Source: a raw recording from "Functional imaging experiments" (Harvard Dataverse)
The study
The authors use two-photon imaging of one mushroom body output neuron type per fly (MBON03, MBON04 or MBON22) in tethered Drosophila on an air-supported ball, in five 5-minute trials. Flies were single- or group-housed (inferred from file labels); some were never given a second fly.

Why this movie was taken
It is one recording of many (27 flies), not chosen for what it shows. This adult female was single-housed and never given a second fly (inferred from "iso-alone"). This is epoch 5 of 5, alone, 2 h after epoch 3; epoch 1 is its control. Neurites of MBON22 (MBON-calyx) express GCaMP6s and tdTomato. One field, three panels: top, green, GCaMP6s (calcium); middle, GCaMP6s dF/F, black (0 or less) through purple and orange to pale yellow (1 or more), F0 being each pixel's 20th percentile in this movie, with dim pixels damped; bottom, magenta, tdTomato, a calcium-insensitive structural marker. Single plane, 0.386 µm/pixel, orientation unknown; 300 frames, 1.00 s apart, each a mean of 8 raw frames. No timed stimulus; walking not shown. Aligned on tdTomato and smoothed, edges filled by reflection; focal drift, deformation and bleaching uncorrected, so changes shared with tdTomato may not be calcium. The authors excluded the first minute because of possible laser-onset effects.

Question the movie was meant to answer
Does GCaMP6s signal in MBON22 neurites change over this trial, where and when, and is any change independent of tdTomato?

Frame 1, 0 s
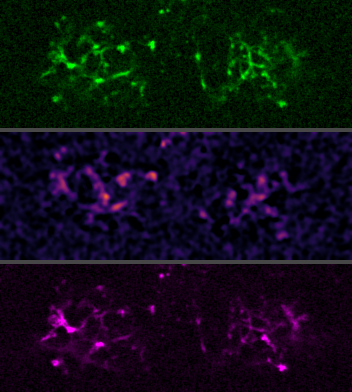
MBON22 is a mushroom body output neuron whose dendrites lie in the calyx, pedunculus and lateral horn, where Kenyon cells drive it, and whose axon terminates on both sides of the brain in the crepine (PMC4273437). There is one such cell per hemisphere. The two arbors here lie only about 65 µm apart, with thin, beaded neurites between them, which probably fits paired crepine terminals better than the widely separated calyces, though the plane's location is not given. Depolarisation opens voltage-gated calcium channels in such neurites. GCaMP6s brightens when it binds that calcium, and it decays over a second or more, so 1-s averages show slow changes rather than spikes. With no timed stimulus, this trial probes ongoing activity in an isolated fly, and tdTomato tests whether a change is more than movement or focus.

At the start, several neurites sit above their own low baseline. Moderate dF/F, roughly half the scale, marks patches in the inner part of one arbor and the bead beside it, with weaker patches in the other arbor. Some tdTomato-bright swellings stay near baseline, so dF/F does not simply follow marker abundance. This could be mildly raised calcium. However, F0 is a low percentile, so values above zero are expected, and laser onset, bleaching or focus could also contribute; one frame cannot separate these.

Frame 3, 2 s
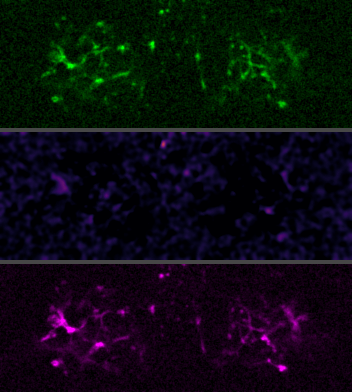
MBON22's neurites lose about a quarter of their GCaMP6s signal in both arbors within two seconds, while tdTomato changes by only about 2 per cent, so this loss is not a change of plane. Calcium may be falling back from a raised level, or the onset of laser scanning may be dimming the sensor. The arbor with weaker patches is mostly down by 1 s, while the inner branches and neighbouring bead of the other keep some dF/F until they too drop by 2 s. Much of both arbors is now at or below F0. tdTomato keeps the main branches, swellings and inner branches at similar brightness, which leaves little room for a focal contribution.

If this is calcium, pumps and buffering are probably clearing it as drive wanes, at a pace that suits GCaMP6s decay. A near-joint fall is natural if the arbors are axon terminals, because each MBON22 projects to both sides (PMC4273437), but a laser-onset effect would also act on both. An outer patch of one arbor and a small spot between the arbors stay modestly raised, so the decline is uneven.

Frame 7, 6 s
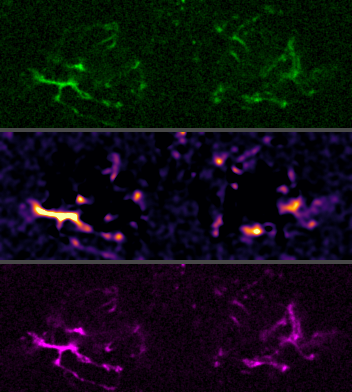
The fly's brain has most likely moved along the optical axis, carrying a different layer of MBON22's neurites into the imaged plane; this is not evidence of a calcium surge. From 2 to 4 s the same branches stay in the plane and GCaMP6s falls by a further 15 per cent or so while tdTomato barely changes; dF/F cannot show this, because both arbors are already at its floor. At 5 s old and new branches appear together, and by 6 s a thick forked neurite dominates one arbor, the other shows a different set of branches, and the beaded neurites between them have gone. tdTomato shows the same replacement in both arbors, and neurites cannot regrow that fast.

The forked neurite saturates dF/F because it now fills pixels whose F0 was set when they held mostly dim neuropil, while the departed branches leave values at or below zero. The fly's own muscles, in a leg, proboscis or abdominal movement, probably pushed the brain, though stage or holder drift is possible. Calcium could also have changed, but these pixels no longer sample the same membrane, so dF/F cannot show it.

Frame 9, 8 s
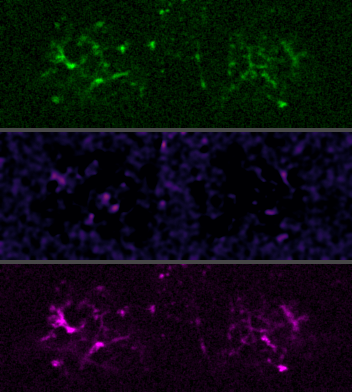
The fly's brain settles back toward its earlier depth, so the loss of signal here is mostly MBON22's thick forked neurite leaving the imaged plane, not calcium being cleared from it. At 7 s the fading fork and the returning branches appear together, either at an intermediate depth or because the brain moved within that 1-s average. By 8 s the fork has gone, both arbors show finer branches, and a thin beaded neurite lies between them again. tdTomato makes the same exchange.

A round trip of about three seconds favours a brief body movement by the fly over steady stage drift, though its muscles are not seen. With familiar branches back, dF/F is mostly near or below baseline, with only small, modest patches. GCaMP6s decays slowly enough that a large calcium rise during the movement would probably have left a wider residue; a small or brief one could have been missed.

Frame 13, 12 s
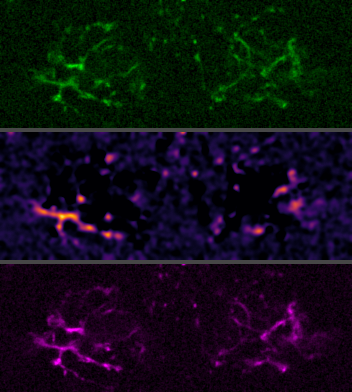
The fly's brain keeps shifting in depth, so different layers of MBON22's neurites pass through the imaged plane and most of the apparent activity is anatomical. At 9 s both arbors lose their familiar branches and the neurite between them fades; at 10 s the familiar layer is back, and by 11 to 12 s a long forked neurite and other new branches replace it. tdTomato makes each exchange. The 9 s layer has less in common with the fork layer than the familiar layer does, so the brain probably moved to opposite sides of its resting depth.

The return at 10 s is informative: dF/F is near or below baseline almost everywhere, and GCaMP6s relative to tdTomato is no higher than at 4 s in the same layer, leaving no sign of a slowly decaying calcium rise. The fork's dF/F climbs from 11 to 12 s as the plane moves further toward the fork in tdTomato, which accounts for the rise, though a little added calcium cannot be excluded. Repeated excursions fit bouts of body movement, perhaps walking or grooming, though neither is seen.

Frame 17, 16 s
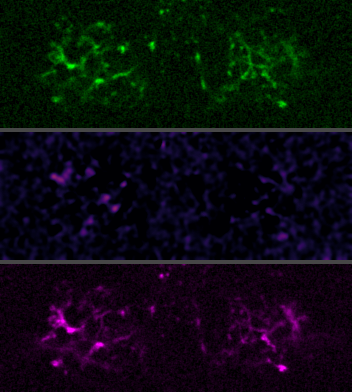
The fly's brain completes another excursion in depth, carrying MBON22's thicker neurites into the imaged plane and out again. By 13 s the fork in one arbor and a branched trunk in the other have thickened and saturate dF/F, while the midline neurite is lost. The same layer is still in the plane at 14 s; at 15 s it is a mixture of fork and familiar branches, and by 16 s finer branches fill both arbors. tdTomato follows the same sequence, so the 12 s layer was probably a partial displacement toward the fork.

The fork's dF/F rises and falls with its position, which weakens the case for added calcium at 12 s. At 16 s, however, the neurites carry about a fifth more GCaMP6s signal than in the same layer at 10 s, with tdTomato slightly lower. dF/F shows this only as a few modest patches because the arbors started below F0. This could be a small calcium rise around the movement, or the sensor recovering after laser onset; it is far short of a surge.

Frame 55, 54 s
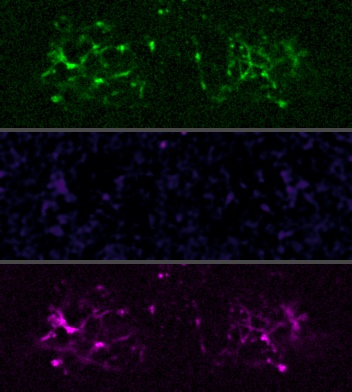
The fly's brain is displaced once more, for about six seconds, and after it settles MBON22's neurites begin to regain GCaMP6s signal that tdTomato does not share. From 17 to 22 s the plane holds the layer glimpsed at 9 s, on the opposite side from the fork: a curved branch and a row of upper patches in one arbor saturate dF/F, and scattered beads brighten in the other. tdTomato makes the same exchange and loses the midline neurite, so this is anatomy. The familiar layer returns at 23 s. At 28 to 29 s a lower neurite raises dF/F as the brain moves a little the other way, toward the fork.

From 35 to 54 s much the same branches stay in both arbors, suggesting a calmer body. At matched depth GCaMP6s climbs by about a fifth between 35 and 41 s and mostly stays there, while tdTomato is flat. dF/F barely shows it, apart from weak outer patches in both arbors around 41 s, because most of the arbor is still below an F0 set over the whole trial. A shared rise in calcium is possible; slow recovery of the sensor after laser onset would look similar.

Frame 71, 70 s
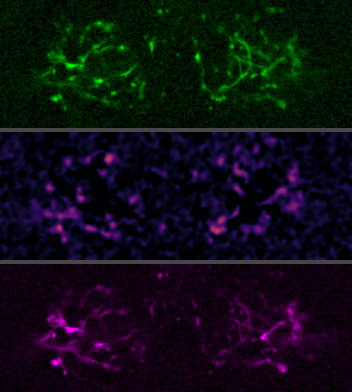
MBON22's neurites keep slowly brightening in GCaMP6s while the fly's brain stays fairly still until about 67 s; the sharp new dF/F patches at 70 s are mostly a slight shift in depth. From 54 to 67 s both arbors keep nearly the same branches, with only weak dF/F patches at 57 s that are gone by 62 s. Across the interval GCaMP6s runs nearly a tenth higher than in the preceding half-minute at similar depth, with tdTomato unchanged, so dF/F near zero hides a real change in sensor signal.

At 70 s a curved lower neurite links the thin midline neurite to one arbor, suggesting that they are continuous parts of the same cell, while the other arbor gains a long lower branch. tdTomato shows these branches too, and the larger dF/F patches largely follow them; the shift is toward the fork side but smaller than the early excursions. The linking neurite is brighter in GCaMP6s than in tdTomato; the midline neurite already was at 54 s, so this may reflect different reporter levels. Coming after the first minute, the displacement is unlikely to be a laser-onset effect.

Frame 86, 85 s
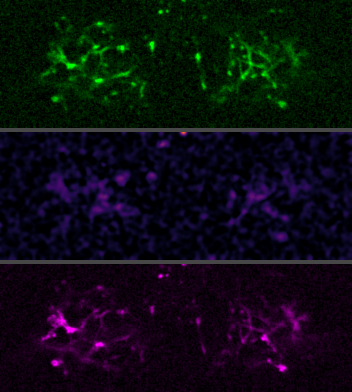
The fly's brain drifts back through its resting depth and slightly past it, and this small movement explains most of the dF/F changes in MBON22's neurites. The patches seen at 70 s mostly fade by 72 s, recur weakly in similar places around 75 to 78 s, and fade again by 80 s. The curved linking neurite persists through most of this, then is largely lost by 85 s, leaving a shorter midline neurite. tdTomato loses it too. Recurrence in the same places fits repeated small displacements better than separate calcium events.

From 82 s a different dF/F rise spreads through both arbors, and by 85 s it sits on the inner branches and a bead between them. tdTomato in the inner branches of the clearer arbor also brightens, by about 30 per cent between 75 and 85 s against some 40 per cent in GCaMP6s, so the plane has moved toward the layer seen from 17 to 22 s. The small excess fits a slow climb of GCaMP6s across both arbors, about 6 per cent above the previous interval at matched depth, with tdTomato flat. That part could be calcium.

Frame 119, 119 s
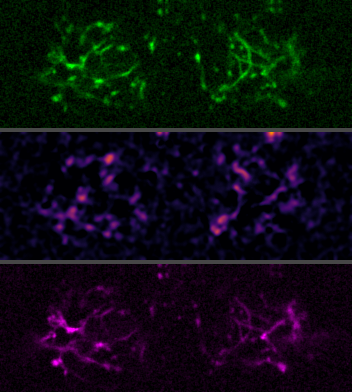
The fly's brain again moves by small amounts in depth, and beneath this flicker MBON22's neurites gain a little more GCaMP6s signal. The inner-branch pattern of 85 s has given way by 97 s to a weak, diffuse dF/F. From there two patterns alternate: one at 103 s, then at 108 s a weak rise on the inner branches and neighbouring bead, much as at 85 s, then mostly diffuse again at 113 s. In the inner branches GCaMP6s and tdTomato rise and fall together, so the alternation is the plane moving to either side of its resting depth.

By 119 s the strongest dF/F follows newly sharp neurites: a long branch and the lower inner end of one arbor, and upper and lower branches of the other. tdTomato shows much the same rearrangement, while the midline neurite thins in it. Several of these patches were already weakly raised at 103 s, so that rise was a smaller shift the same way. Between about 92 and 98 s, at matched depth, GCaMP6s steps up by roughly 6 per cent while tdTomato holds. A modest calcium rise shared by the two sides is possible; it is not a surge.

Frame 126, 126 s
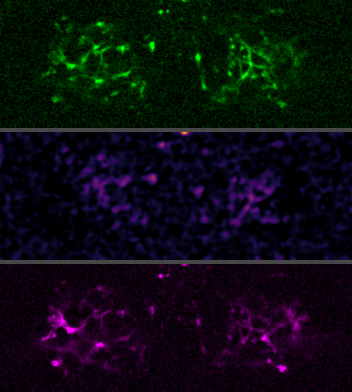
The fly's brain leaves the 119 s depth within about a second, and by 126 s it has shifted slightly the other way, so MBON22 again shows no clear calcium surge. The strong patches on the lower inner end and long branch of one arbor, and on the other arbor's upper and lower branches, are mostly gone by 120 s. So quick a loss suits displacement better than clearance of GCaMP6s-bound calcium, and supports reading that rise as anatomical.

From 121 to 124 s a weak dF/F rise lies in both arbors, broadest in the inner branches. By 125 to 126 s it is concentrated on inner branches of both arbors and the beads between them, much as at 85 and 108 s. Outer regions fall below baseline as tdTomato's lower branches dim, and in the clearer arbor the inner branches brighten in tdTomato by about as much as in GCaMP6s, roughly a fifth to a quarter since 120 s. This third appearance therefore needs no extra calcium; the plane has moved back toward the layer first seen at 9 s.

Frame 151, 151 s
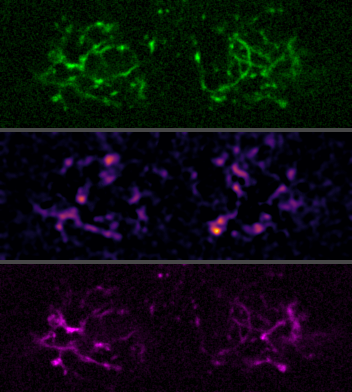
The fly's brain makes two similar small shifts in depth, at 130 s and again by 151 s, and between them MBON22's neurites hold a steady GCaMP6s level. Both times the strongest dF/F falls on the lower inner end and inner upper branches of one arbor and on upper patches of the other, much as at 119 s. By 151 s the linking neurite runs unbroken from the midline into its arbor, and a long lower branch stretches across the other. tdTomato gains these lower branches too, while central branches that were weakly raised fall to baseline, so a different layer is in the plane.

At 134, 143 and 147 s the inner-branch pattern returns, strongest at 147 s. The clearer inner branches brighten in tdTomato each time, almost in proportion to GCaMP6s, which ties this pattern to a recurring depth on the opposite side from the fork. At 139 s a faint dF/F is spread through both arbors. At matched depth the arbors' GCaMP6s relative to tdTomato barely changes over this interval, so the earlier slow gain has paused here and no new calcium event is needed.

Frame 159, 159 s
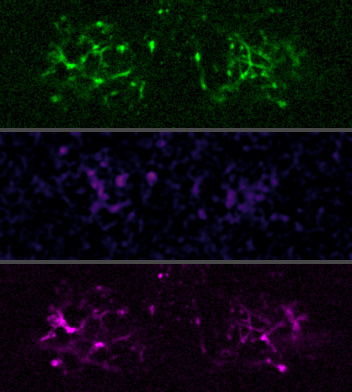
The fly's brain holds the displaced depth for another second, then snaps back by 153 s, after which MBON22's neurites show no calcium surge and slightly less GCaMP6s signal. At 152 s the 151 s patches strengthen in place, most on the linking neurite's lower inner end and the inner upper branches of its arbor. One second later they have collapsed, which is fast for GCaMP6s, and tdTomato loses the long lower branches in the same second, so the layer has changed again.

From 154 to 156 s a diffuse, weak dF/F spreads through both arbors. The background outside the arbors also rises briefly, so part of it is not specific to MBON22. It thins by 158 s. At 159 s the familiar inner-branch and bead pattern is back, with tdTomato brighter in the clearer inner branches, which again suggests a recurring depth. By then the arbors' GCaMP6s is some 6 to 8 per cent below its level in the same layer at 147 s while tdTomato is unchanged, a small decline that could be calcium falling in both arbors.

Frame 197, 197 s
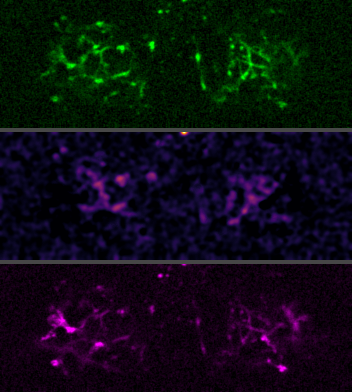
MBON22's neurites show two things at once: a second-by-second flicker of the familiar inner-branch pattern, which is small movement of the brain, and a slower, modest GCaMP6s rise in both arbors. dF/F on the inner branches and neighbouring bead nearly fades at 165 s, is clear at 172, 178 and 184 s with dips between, is weaker at 191 s and partly returns by 197 s. Each clear moment coincides with brighter tdTomato in the clearer inner branches, and each dip with dimmer tdTomato, so the flicker needs no calcium.

Comparing moments at the same depth, the arbors' GCaMP6s rises by about a tenth from 161 s to around 180 s, with no change in tdTomato, and falls most of the way back by 197 s. This is a good candidate for a modest calcium rise lasting tens of seconds. It is shared by both arbors, as expected if each MBON22 supplies terminals on both sides, although common input to the two cells would also do it. By 197 s the background is slightly raised, while areas beside the arbors fall to baseline or below.

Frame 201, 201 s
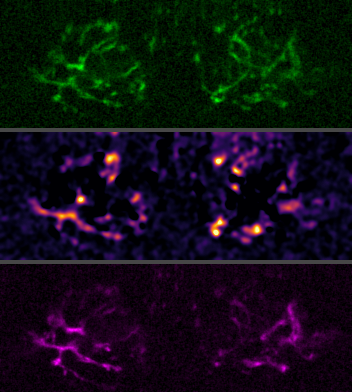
The fly's brain moves abruptly in depth between 200 and 201 s, carrying another layer of MBON22's neurites into the imaged plane, so the intense dF/F is not good evidence of a calcium surge. A long forked neurite appears in one arbor and angled outer branches in the other. tdTomato shows the same exchange, and the familiar central branches drop below baseline. Raw GCaMP6s is no brighter overall; summed over the usual arbors it falls, and relative to tdTomato it does not rise. This also fits saturation from low local F0. It resembles the early excursions and probably reflects a body movement.

Before that, the inner-branch rise persists to 199 s and then thins to a weak, diffuse signal in both arbors at 200 s. tdTomato in the clearer inner branches dims in the same second, by almost as large a fraction as GCaMP6s, so the thinning is a small shift in depth just ahead of the large one rather than waning calcium.

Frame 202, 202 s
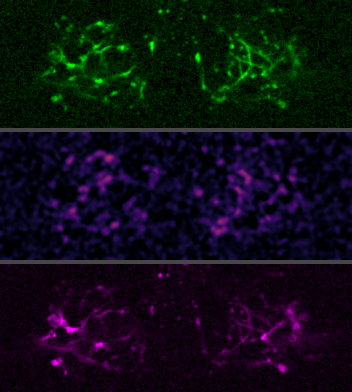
The fly's brain springs back within about a second, returning MBON22's familiar neurites to the imaged plane, so the intense dF/F at 201 s was mostly displacement. The long fork in one arbor and the bright outer branch of the other fade in tdTomato. Central branches, the beads between the arbors and the thin neurite linking one of them to its arbor return in both markers. GCaMP6s usually unbinds calcium too slowly for saturated patches to collapse this fast, which strengthens that reading. The quick out-and-back excursion again suggests a brief body movement, though none is seen.

A faint fork remains in tdTomato, so this average probably includes the end of the shift or an incomplete return. Weak dF/F is scattered through both arbors, strongest on inner branches and the linking neurite's lower end, as expected from that residual offset. GCaMP6s relative to tdTomato is close to its level just before the movement, so no more than a very small calcium rise accompanied it.

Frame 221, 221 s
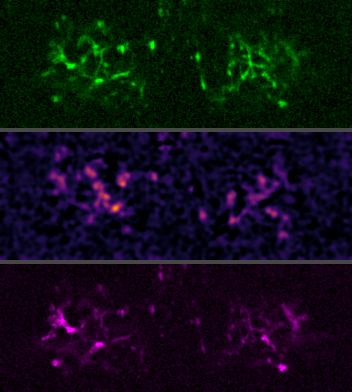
The fly's brain settles after the 201 s excursion, then shifts the opposite way from about 218 s, so the rise in MBON22's inner branches is mostly anatomical. The weak scattered dF/F left at 202 s largely fades by 205 s. From 208 to 215 s only a faint, diffuse signal recurs in both arbors while tdTomato keeps nearly the same branches, leaving little evidence of calcium lingering from the movement.

At 218 s the familiar inner-branch pattern returns in one arbor, with a weaker rise in the other. It peaks briefly at 221 s, when dF/F strengthens along those inner branches and in patches of the other arbor, while tdTomato shows a rearranged set of branches, loses much of the lower ones and thins the linking neurite. tdTomato in the clearer inner branches has brightened almost as much as GCaMP6s, and the plane resembles the layer seen at 9 s and from 17 to 22 s. The background is raised too. At matched depth the arbors' GCaMP6s stands only slightly higher relative to tdTomato than before 200 s, so any calcium change is small and slow.

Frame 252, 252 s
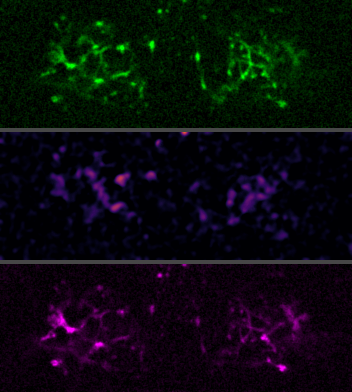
The fly's brain moves partly back from its 221 s depth and keeps making small excursions, while MBON22's GCaMP6s signal holds at the level it has slowly reached. The strong dF/F on one arbor's inner branches weakens by 226 s and is faint and diffuse in both arbors by 231 s. tdTomato regains an oblique branch in the other arbor over the same interval, which supports reading the 221 s peak as displacement. The background was also raised at 221 and 226 s and then falls, so part of the earlier rise was not specific to MBON22.

From 237 to 252 s the inner branches and neighbouring beads sharpen in one arbor, most strongly around 245 s, with a weaker signal in the other. tdTomato in the clearer inner branches brightens and dims in step, so these are repeated small moves toward the 9 s layer rather than bursts of synaptic drive. At matched depth GCaMP6s relative to tdTomato is essentially steady through the interval.

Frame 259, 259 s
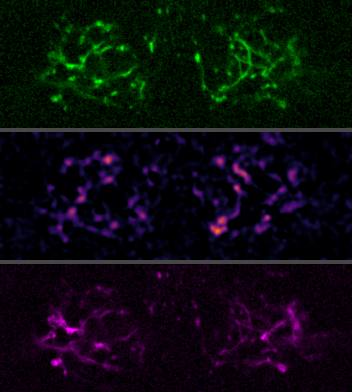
The fly's brain shifts in depth between about 257 and 259 s, so MBON22's new bright patches are another layer of its neurites rather than a calcium surge. By 259 s the linking neurite runs from near the midline into its arbor, with the strongest dF/F at its lower inner end and on inner upper branches, much as at 119, 130 and 151 s. tdTomato gains long lower branches in both arbors, while the other arbor's formerly raised central branches fall to baseline. At 258 s both patterns are weakly present, which fits an intermediate depth.

Before this, the inner-branch rise persists and peaks slightly at 255 to 256 s, then is weaker and more diffuse by 257 s. The clearer inner branches follow the same course in tdTomato, so the peak and the fall are one continuous movement: first slightly toward the 9 s layer, then through the resting depth toward the fork. Waning synaptic input is not needed to explain it.

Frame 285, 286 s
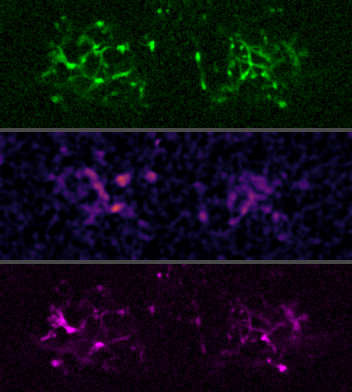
The fly's brain has left the 259 s depth by about 261 s, and MBON22's inner-branch dF/F then rises and falls with further small movements. The strong patches on the inner upper branches are lost quickly, while the linking neurite's lower end fades through 268 s. tdTomato loses long lower branches too, which supports reading the 259 s peak as displacement. Until 272 s a weak, diffuse dF/F fills both arbors.

At 276 s the inner branches and beads sharpen, soften again at 281 to 283 s as the plane moves toward the fork, and are strongest at 286 s. tdTomato in the clearer inner branches makes the same alternation, and by 286 s the clearest branch-shaped patch in one arbor follows a branch that tdTomato also reveals more clearly. The weak, diffuse dF/F that persists at the resting depth is different: GCaMP6s there runs slightly higher than in the previous half-minute, with tdTomato flat, continuing the slow gain in both arbors. That gain is compatible with slightly raised calcium.

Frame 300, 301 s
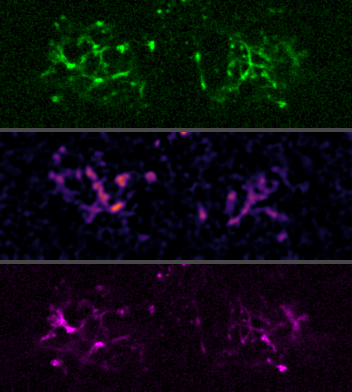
MBON22 ends the trial with a sharp inner-branch pattern that is mostly a small shift in depth, on top of a slow gain in GCaMP6s that tdTomato does not share. The pattern is clear at 288 s, gives way to a weak, diffuse signal by 291 s, returns at 294 s, softens at 296 s and is sharpest at 301 s, in both arbors. tdTomato in the clearer inner branches brightens each time, and at 301 s the plane has moved again toward the layer seen at 9 s; one arbor's lower outer branch also sharpens in both markers.

Compared at the same depth, the arbors' GCaMP6s is now about 15 per cent above its level just after the first minute and about 40 per cent above 34 s, while tdTomato has faded by about 5 per cent. Bright spots near the midline outside the arbors show no comparable gain, so it is not a general change in detection. The neurites between the arbors and both arbors share it. Slowly rising calcium in MBON22 would explain it; slow recovery or photoconversion of the sensor under the laser could contribute. No fast, cell-wide surge appears.

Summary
MBON22 collects Kenyon cell input in the calyx and sends axon terminals to the crepine on both sides (PMC4273437). The paired arbors here, about 65 µm apart and joined by thin beaded neurites, are probably those terminals rather than the two calyces. Three processes overlap. First, GCaMP6s falls by about a third from 0 to 4 s while tdTomato falls about 5 per cent. Second, the brain moves in depth: large excursions bring a thick forked neurite into the plane at 5 to 7, 11 to 15 and 201 s, and a layer on the opposite side at 9 and 17 to 22 s. Smaller moves toward the fork come around 28, 70, 119, 130, 151 and 259 s, and small moves the other way produce the recurring inner-branch pattern (85, 108, 126, 147, 172 to 199, 221, 245, 255, 286 and 301 s). Third, GCaMP6s slowly recovers: at matched depth it rises by about 40 per cent from 34 s to the end, most of it by about 100 s, while tdTomato fades slightly. No fast cell-wide calcium surge was seen.

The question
Yes, with a caution about cause. The sharp dF/F changes are displacement: in the clearer inner branches, second-by-second GCaMP6s and tdTomato changes correlate at about 0.96 after the first minute. The change independent of tdTomato is slow and shared by both arbors and the neurites between them: a fall in the first seconds, then a climb. After the excluded first minute it amounts to about 15 per cent, with a swing of about a tenth from a low near 161 s to a peak near 180 s. Bright spots outside the arbors do not show it. dF/F hides much of it, because early values lie below F0. The same fly's other trials mostly also start with a fall, so laser onset probably contributes there. Their later course differs: slow waxing and waning in epochs 2 and 3, a late rise in epoch 1, and a step near 199 s in epoch 4. The slow signal is therefore not a fixed response to scanning. One fly cannot show an effect of isolation or time.

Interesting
1. The slow GCaMP6s signal moves together in the two arbors. One axon supplying both sides, or input shared by the two cells, would do this, as would a sensor effect of the laser. I am confident of the change, moderately that calcium contributes. The same scan with a calcium-insensitive GFP, and with MBON22 silenced, would separate these; labelling one cell would test the shared-axon idea.

2. The slow rise is largest on inner branches, beads and the midline neurite, and small on the outer, tdTomato-rich trunks. Calcium may enter mainly at release sites, or the trunks may carry less GCaMP6s. Confidence is moderate, because a residual depth offset could exaggerate the difference. Volumetric imaging with a presynaptic marker would test it.

3. Brain displacements come as brief excursions to either side of a resting depth, clustered early. They may mark bouts of movement, but the fly is not seen. GCaMP6s was about a fifth higher at 16 s than at 10 s in the same layer, across one such excursion, while the 201 s excursion left no such gain. Synchronised video of the ball, legs and proboscis would tell fly movement from stage drift and show whether activity accompanies it.

